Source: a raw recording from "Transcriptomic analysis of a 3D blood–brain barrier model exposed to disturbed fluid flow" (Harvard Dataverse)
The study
The authors build bifurcating human vessels lined with hCMEC/D3 brain endothelial cells, surrounded by smooth muscle cells and astrocytes in a collagen-based hydrogel. They expose them to fully developed or disturbed flow and test how flow and lumican, a small proteoglycan, relate to gene expression and barrier function.

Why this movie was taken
It is one of a set of permeability recordings, one per stage position, from vessels with endothelial lumican siRNA, with or without lumican added to the gel. The file name indicates knockdown; no added lumican is named. The assay is inferred: after 24 h of flow, the live vessel is perfused with 4 kDa FITC-dextran at 10 µL/min. Grey is widefield dextran fluorescence; cells are unlabelled. Nominal lumen radius is 472 µm. Position 2 of 2; flow region, flow direction and the delay from dye start to first frame are unknown. 21 frames, about 30 s apart, 0–605 s; 1.94 µm per pixel, field 1.3 mm wide. Binned 3x3, one fixed contrast, gamma 0.8, not registered: whole-field shifts are likely stage or device movement. Widefield images include out-of-focus light, and brightness cannot be compared between movies.

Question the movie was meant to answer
How does dextran fluorescence inside and outside the vessel lumen behave over about 10 min?

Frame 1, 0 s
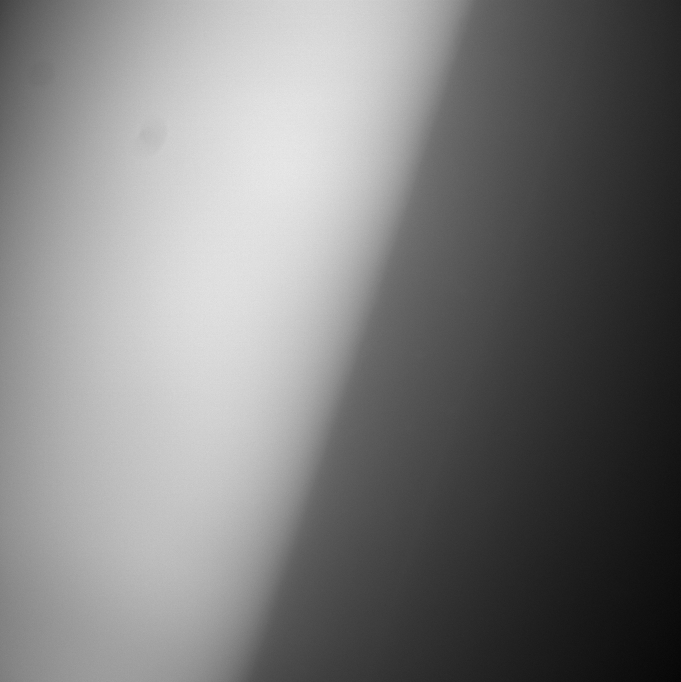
This engineered brain vessel carries FITC-dextran through a lumen lined by hCMEC/D3 endothelial cells, with smooth muscle cells and astrocytes in the surrounding collagen-based gel. In brain endothelium, tight junctions seal the gaps between neighbouring cells and vesicle traffic is low, so a 4 kDa sugar polymer, which has no known dedicated carrier, should cross slowly, mainly between cells. The file name indicates that these endothelial cells received lumican siRNA; the recording probes how well their barrier holds dextran back, though this vessel alone cannot show what the knockdown changed.

The lumen already contains dextran at the first frame, so the initial filling was missed. The wall holds a steep boundary along its whole visible length, with no local plume to suggest a gross tear. The signal fades toward that wall from the lumen side, as expected where a rounded channel becomes shallower.

The gel beside the wall is not dark: its signal declines gradually with distance. Dextran may have crossed before recording began, but out-of-focus light from the deep, bright lumen and uneven illumination could give the same gradient. Only its change over time, relative to the lumen, can help separate leakage from this background. The cells themselves are unlabelled, so junctions and lumican cannot be seen.

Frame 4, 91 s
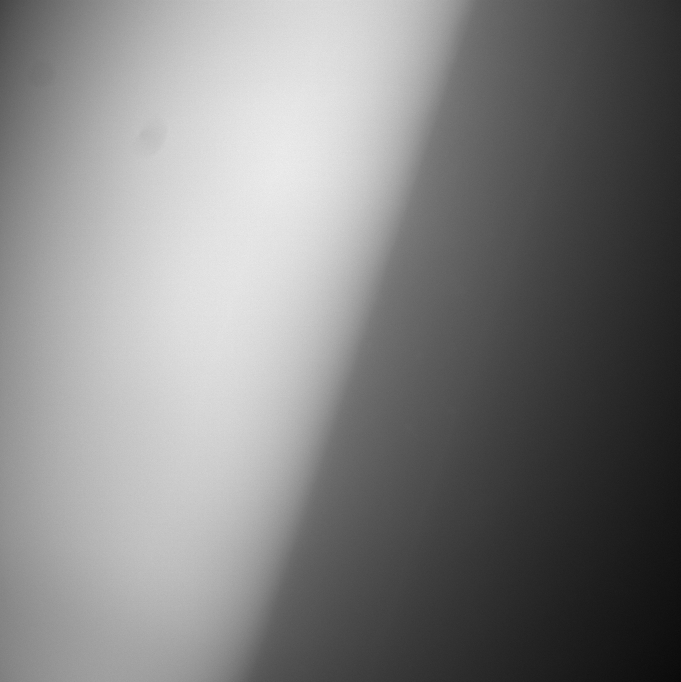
Dextran is probably building up in the gel outside the endothelium: over these 91 s the matrix beside the wall brightens by about a tenth, while the deeper lumen rises only 1–3%. The gel gains more even in absolute light. Extra out-of-focus light from the lumen alone should scale with lumen brightness, so this mismatch favours passage across the wall, though light from vessel segments outside the field could still contribute.

The gel gains the same tenth all along the visible wall without a local jet, which fits many small leaks between endothelial cells better than one tear. Once across, 4 kDa dextran moves in plain collagen gel almost as fast as in water, about 135 µm²/s (PMC3842966), so it should spread roughly 100–200 µm in 90 s. Yet gel 300–400 µm out already gains about two thirds as much as gel at the wall. Newly leaked dye cannot do that; earlier leakage or stray light probably adds to it. The boundary stays steep and in place, so the lining still holds back most of the dextran.

The lumen is probably flowing. At 30 s a faint streak at least 0.8 mm long lies about 0.12 mm inside the wall, parallel to it, and is gone by 60 s. It is probably a particle or loose cell smeared by flow during the 0.6 s exposure.

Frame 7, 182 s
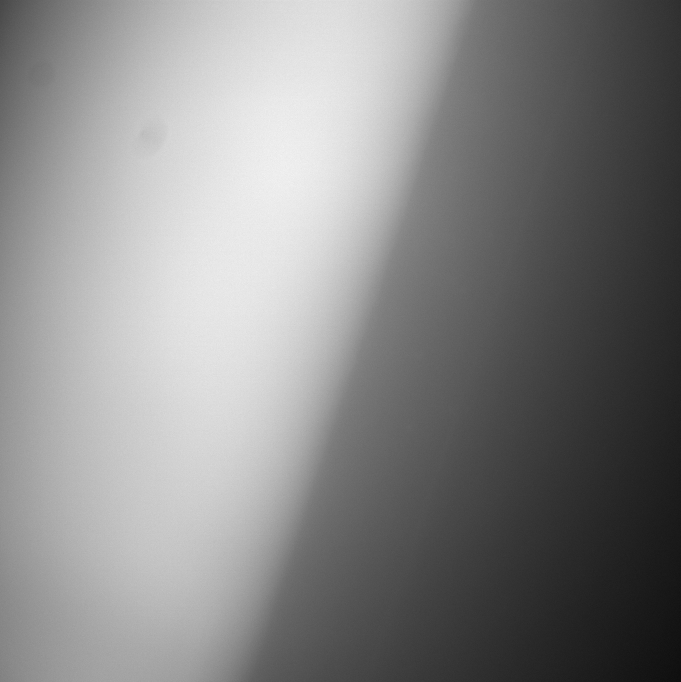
Dextran probably keeps crossing the endothelium into the gel. Between 91 and 182 s the matrix beside the wall brightens again in small steps, while the already bright lumen gains proportionally less, so the mismatch that first suggested leakage has persisted. Perfusion renews the dye inside, so the concentration difference that drives passive diffusion outward is largely maintained. Fluid pushed through the wall by lumen pressure could add to the flux, and this recording cannot separate the two.

Some of the lumen's own slight gain may be dextran that has leaked into gel above or below the vessel, since widefield light sums through depth.

The gel signal still falls smoothly away from the wall, with no jet and no advancing front, which again fits dispersed leakage. The wall boundary stays clear and does not move, so there is no visible vessel contraction or detachment, and the lining still restricts dextran. The farthest gel, 650 µm or more from the wall, gains about a third as much light as the gel beside it. That is too far to be explained by dye newly leaked here.

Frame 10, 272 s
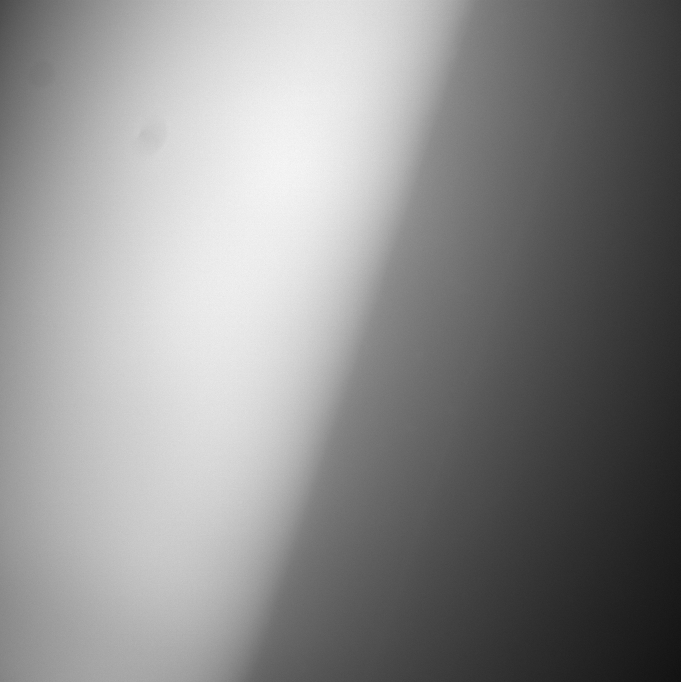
The endothelial lining is still slowing dextran without stopping it, and the gel outside probably keeps filling. From 182 to 272 s the matrix nearest the wall brightens by about another tenth, while the lumen rises proportionally less, so the contrast across the wall narrows slightly, from about 1.9-fold to 1.8-fold. The gel shows no clear plateau, as expected if dye enters faster than diffusion carries it away.

The gain reaches well into the gel and fades with distance. With near-water mobility, dextran that crossed at the start could by now have spread roughly 250–350 µm, passing around the smooth muscle cells and astrocytes. A freshly started leak should therefore show its gain moving outward, but the pattern has hardly changed: gel 300–400 µm out still gains about two thirds as much as gel at the wall, as it did in the first minute and a half. The gel more probably held a spread-out store of leaked dextran before recording began, with stray light on top, and is now filling throughout.

The wall neither moves nor develops a local plume, which argues against a tear opening during perfusion. Steady passage through existing gaps between cells is the simpler reading, though widefield light cannot exclude dye spreading in from vessel segments above, below or outside the field.

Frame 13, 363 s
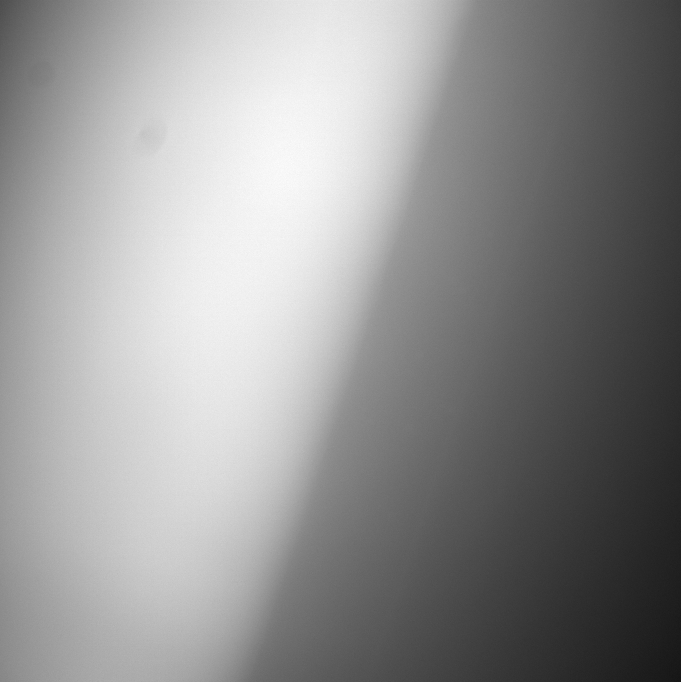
The endothelium probably continues to leak dextran gradually rather than losing its barrier. From 272 to 363 s the gel beside the wall brightens through small successive gains, about a fifth larger than in the first 91 s, while the lumen rises proportionally less, so contrast across the lining narrows further. If junctions were suddenly giving way, the gel should brighten abruptly or a local plume should form, and neither appears.

The lumen shows no loss of dextran, as expected if perfusion replaces what crosses. Outside, the signal still declines smoothly through the matrix without a second boundary, so the smooth muscle cells and astrocytes form no obvious further seal. With near-water mobility, dextran could have spread about 300–400 µm since recording began. Gel beyond that range still gains roughly a third to a half as much as gel at the wall, which needs earlier leakage or stray light.

The wall stays in place and its edge remains clear, so the lining is still the main visible restriction. Whether lumican loss sets this leak rate cannot be judged without a control vessel.

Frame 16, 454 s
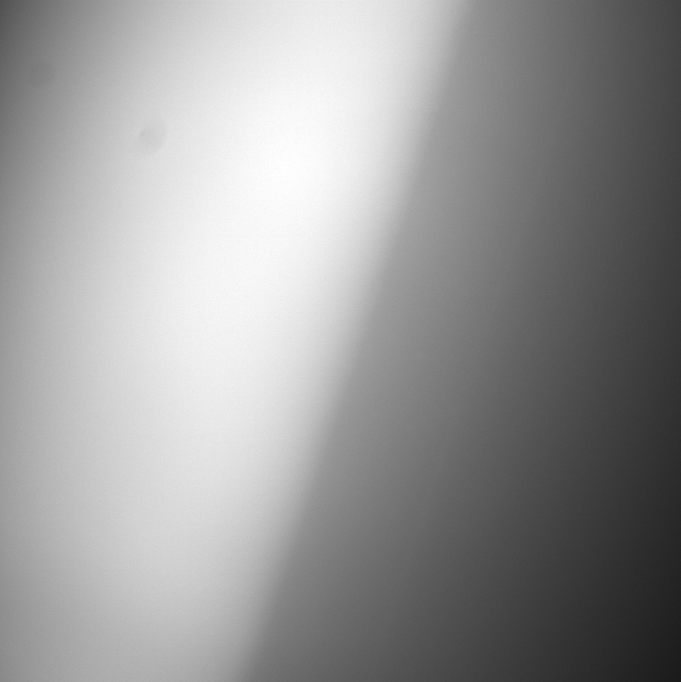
The lining keeps leaking dextran without a jump. From 363 to 454 s the gel beside the wall brightens in small steps along its whole length, by about 9%, and the lumen again gains proportionally less. The lumen's brightest part now nears the display limit, but its dimmer regions also rise only modestly, so the mismatch with the gel does not depend on clipping.

The lumen is also carrying material past the endothelium. At 424 s a thin bright streak about 0.85 mm long lies some 60 µm inside the lumen, parallel to the wall; it is gone by 454 s, when a short one lies at the field edge. The long streak keeps one distance from the wall, ends bluntly and is nearly even in brightness, which fits a particle or shed cell smeared by flow. Crossing that length in the 0.6 s exposure means about 1.4 mm/s, whereas 10 µL/min through a round 472 µm-radius channel predicts only about 0.1 mm/s there. Either flow was faster than nominal at that moment, or the streak is a long strand. It gives no direction.

It is unlikely to be a break in the lining, because it stays on the lumen side and leaves no plume in the gel. Passage remains dispersed, with no sign of a sudden junctional failure.

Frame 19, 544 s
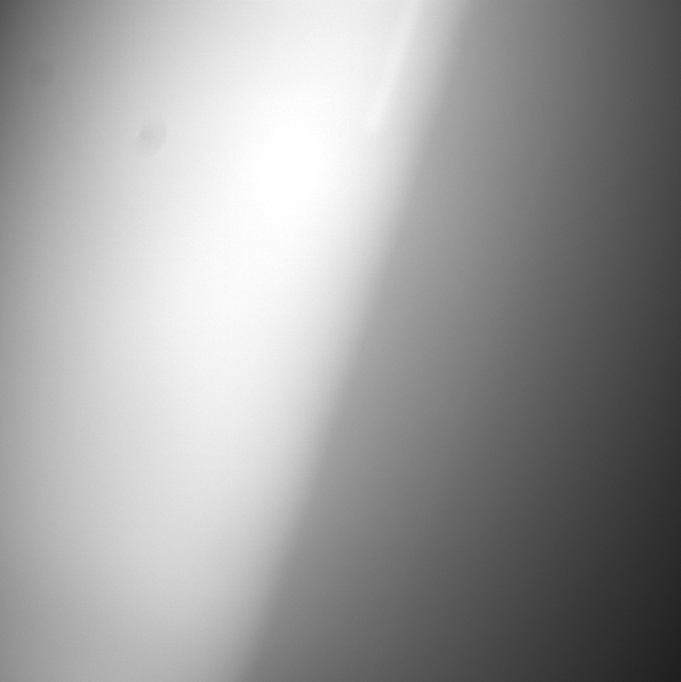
The endothelial lining continues to leak dextran gradually, and a little faster than at the start: from 454 to 544 s the gel beside the whole visible wall gains about a third more light than it did in the first 91 s, by small steps with no plateau. Diffusion into deeper gel still does not balance what enters. The lumen's rising dye signal may drive part of this; a slight loosening of the lining or pressure-driven flow could add to it, and the movie cannot tell them apart. The lumen brightens too; clipping hides only about 2% of it, and the rest shows no sudden rise that would explain the gel's gain. Its boundary with the gel stays clear and fixed, so the barrier still restricts dextran.

Material keeps passing through the lumen. A broad, faint streak appears at 484 s, and at 544 s a bright one enters from the field edge about 0.1 mm inside the wall, parallel to it. The gel beside them shows no plume. The visible part at 544 s, nearly 0.3 mm, would need at least about 0.4 mm/s within the exposure, again above the 0.2 mm/s expected there at the nominal flow and radius. Recurrent streaks of different length and sharpness fit moving particles or shed cells at several depths better than one strand of debris.

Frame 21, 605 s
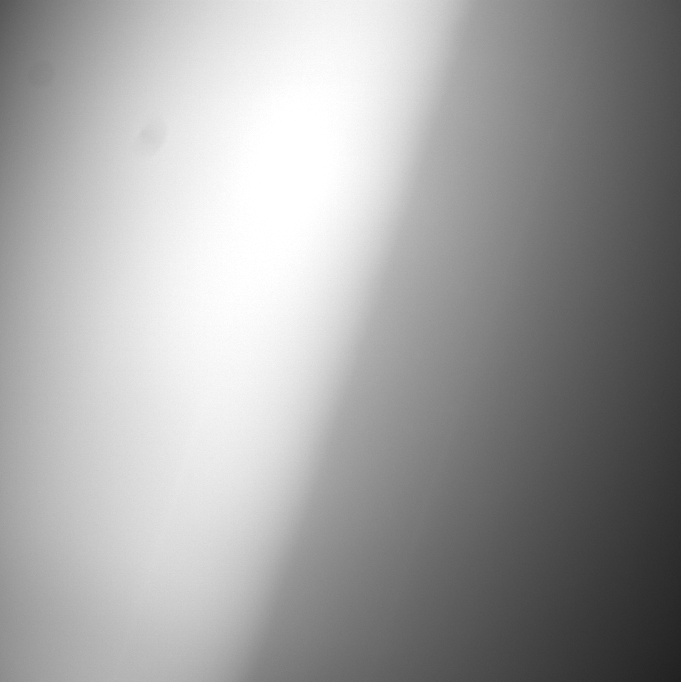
The endothelial lining ends the recording still working as a leaky filter. From 544 to 605 s the gel along the whole wall brightens again, about a third faster than in the first 91 s, with no plateau, plume or jump. The simplest reading remains slow passage through many small gaps, driven by a lumen that perfusion keeps full. With near-water mobility, dextran that crossed at the start could by now have spread roughly 400–500 µm, reaching much of the visible gel but not its farthest corner.

The lumen brightens too, and its clipped core widens to about 6% of its visible area. The unclipped remainder rises no faster than before, so extra stray light from the lumen does not explain the late gel gain. The streak is gone by 575 s and the gel beside it gains no plume, consistent with transient material in the lumen rather than a break.

Over ten minutes the gel beside the wall has brightened by about 84%, evenly along its length, against about 16% for the unclipped lumen, and the contrast across the lining has fallen from about 2.2-fold to 1.5-fold. The boundary is softer but has not moved, so the barrier never visibly collapses. In other work hCMEC/D3 monolayers are only moderately tight, probably because they make little claudin-5 (PMC7449095), so some leak is expected without knockdown. Whether losing lumican raised it requires control vessels.

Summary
An hCMEC/D3 endothelial lining separates a dextran-filled lumen from gel containing smooth muscle cells and astrocytes. Its junctions should slow a 4 kDa tracer, while perfusion should keep the lumen supplied. Dextran already fills the lumen at 0 s, across a steep boundary from a dimmer gel that already carries signal.

The gel beside the wall brightens by about a tenth by 91 s and by about 84% by 605 s, without a plateau and slightly faster late than early. The unclipped lumen gains only about 16%, so the contrast across the lining falls from about 2.2-fold to 1.5-fold. The rise is even along the whole visible wall, with no plume or sudden jump. Dextran therefore probably passes through many small leaks by diffusion, perhaps aided by pressure-driven flow, then spreads through the gel. The boundary softens but stays in place, so the lining visibly neither tears nor detaches and still restricts dextran at 605 s. Transient streaks inside the lumen, clearest at 30, 424 and 544 s, leave no leak beside them. The cells, their junctions and lumican are not visible.

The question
Fluorescence rises on both sides of the wall over ten minutes, more in the gel both proportionally and in absolute light. The gain is largest just outside the wall and falls off into the gel and into the lumen, as expected if dextran collects around the vessel. Clipping reaches only about 6% of the visible lumen by 605 s and does not change this.

The movie answers clearly how both signals behave. It supports leakage without proving it or giving a reliable permeability: filling was missed and stray light is mixed in. The other position of this recording behaves alike, its near-wall gel rising about 80%. Some leak is expected anyway, because hCMEC/D3 monolayers are only moderately tight (PMC7449095). Without a control vessel, the movie cannot show whether lumican knockdown matters.

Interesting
1. The lumen keeps brightening long after it has visibly filled, and most near its edge: about 16% deep inside but about 40% in the last 50 µm before the wall. Dextran may be collecting in gel above and below it, and the dye concentration in the lumen may still be rising. I am confident of the rise and its pattern, not of its cause. Confocal sections and dye measurements at inlet and outlet would separate these.

2. The pattern of gain in the gel is set from the first 30 s and hardly broadens: gel 300–400 µm out always gains about two thirds as much as gel at the wall. Dextran diffusing at about 135 µm²/s (PMC3842966) from a leak that began at 0 s would spread outward over minutes, as a halo visibly does around another vessel of this dataset whose gel began dark. Here dextran had probably leaked before recording; fluid flow through the gel or stray light could add to it. An impermeable-channel control, a 70 kDa tracer and changed lumen pressure, imaged confocally from the moment of filling, would test this.

3. Streaks recur inside the lumen, always parallel to the wall, and none stays in place. Read as particles smeared during the 0.6 s exposure, the longest imply about 1.4 mm/s, several times the nominal flow. They could be shed cells, meaning the lining is losing cells without a visible local leak, or merely debris, and the true flow may have been faster or pulsed. I am sure they are transient, but not what they are. Fast imaging with a nuclear dye, and staining of collected outflow, would identify them.

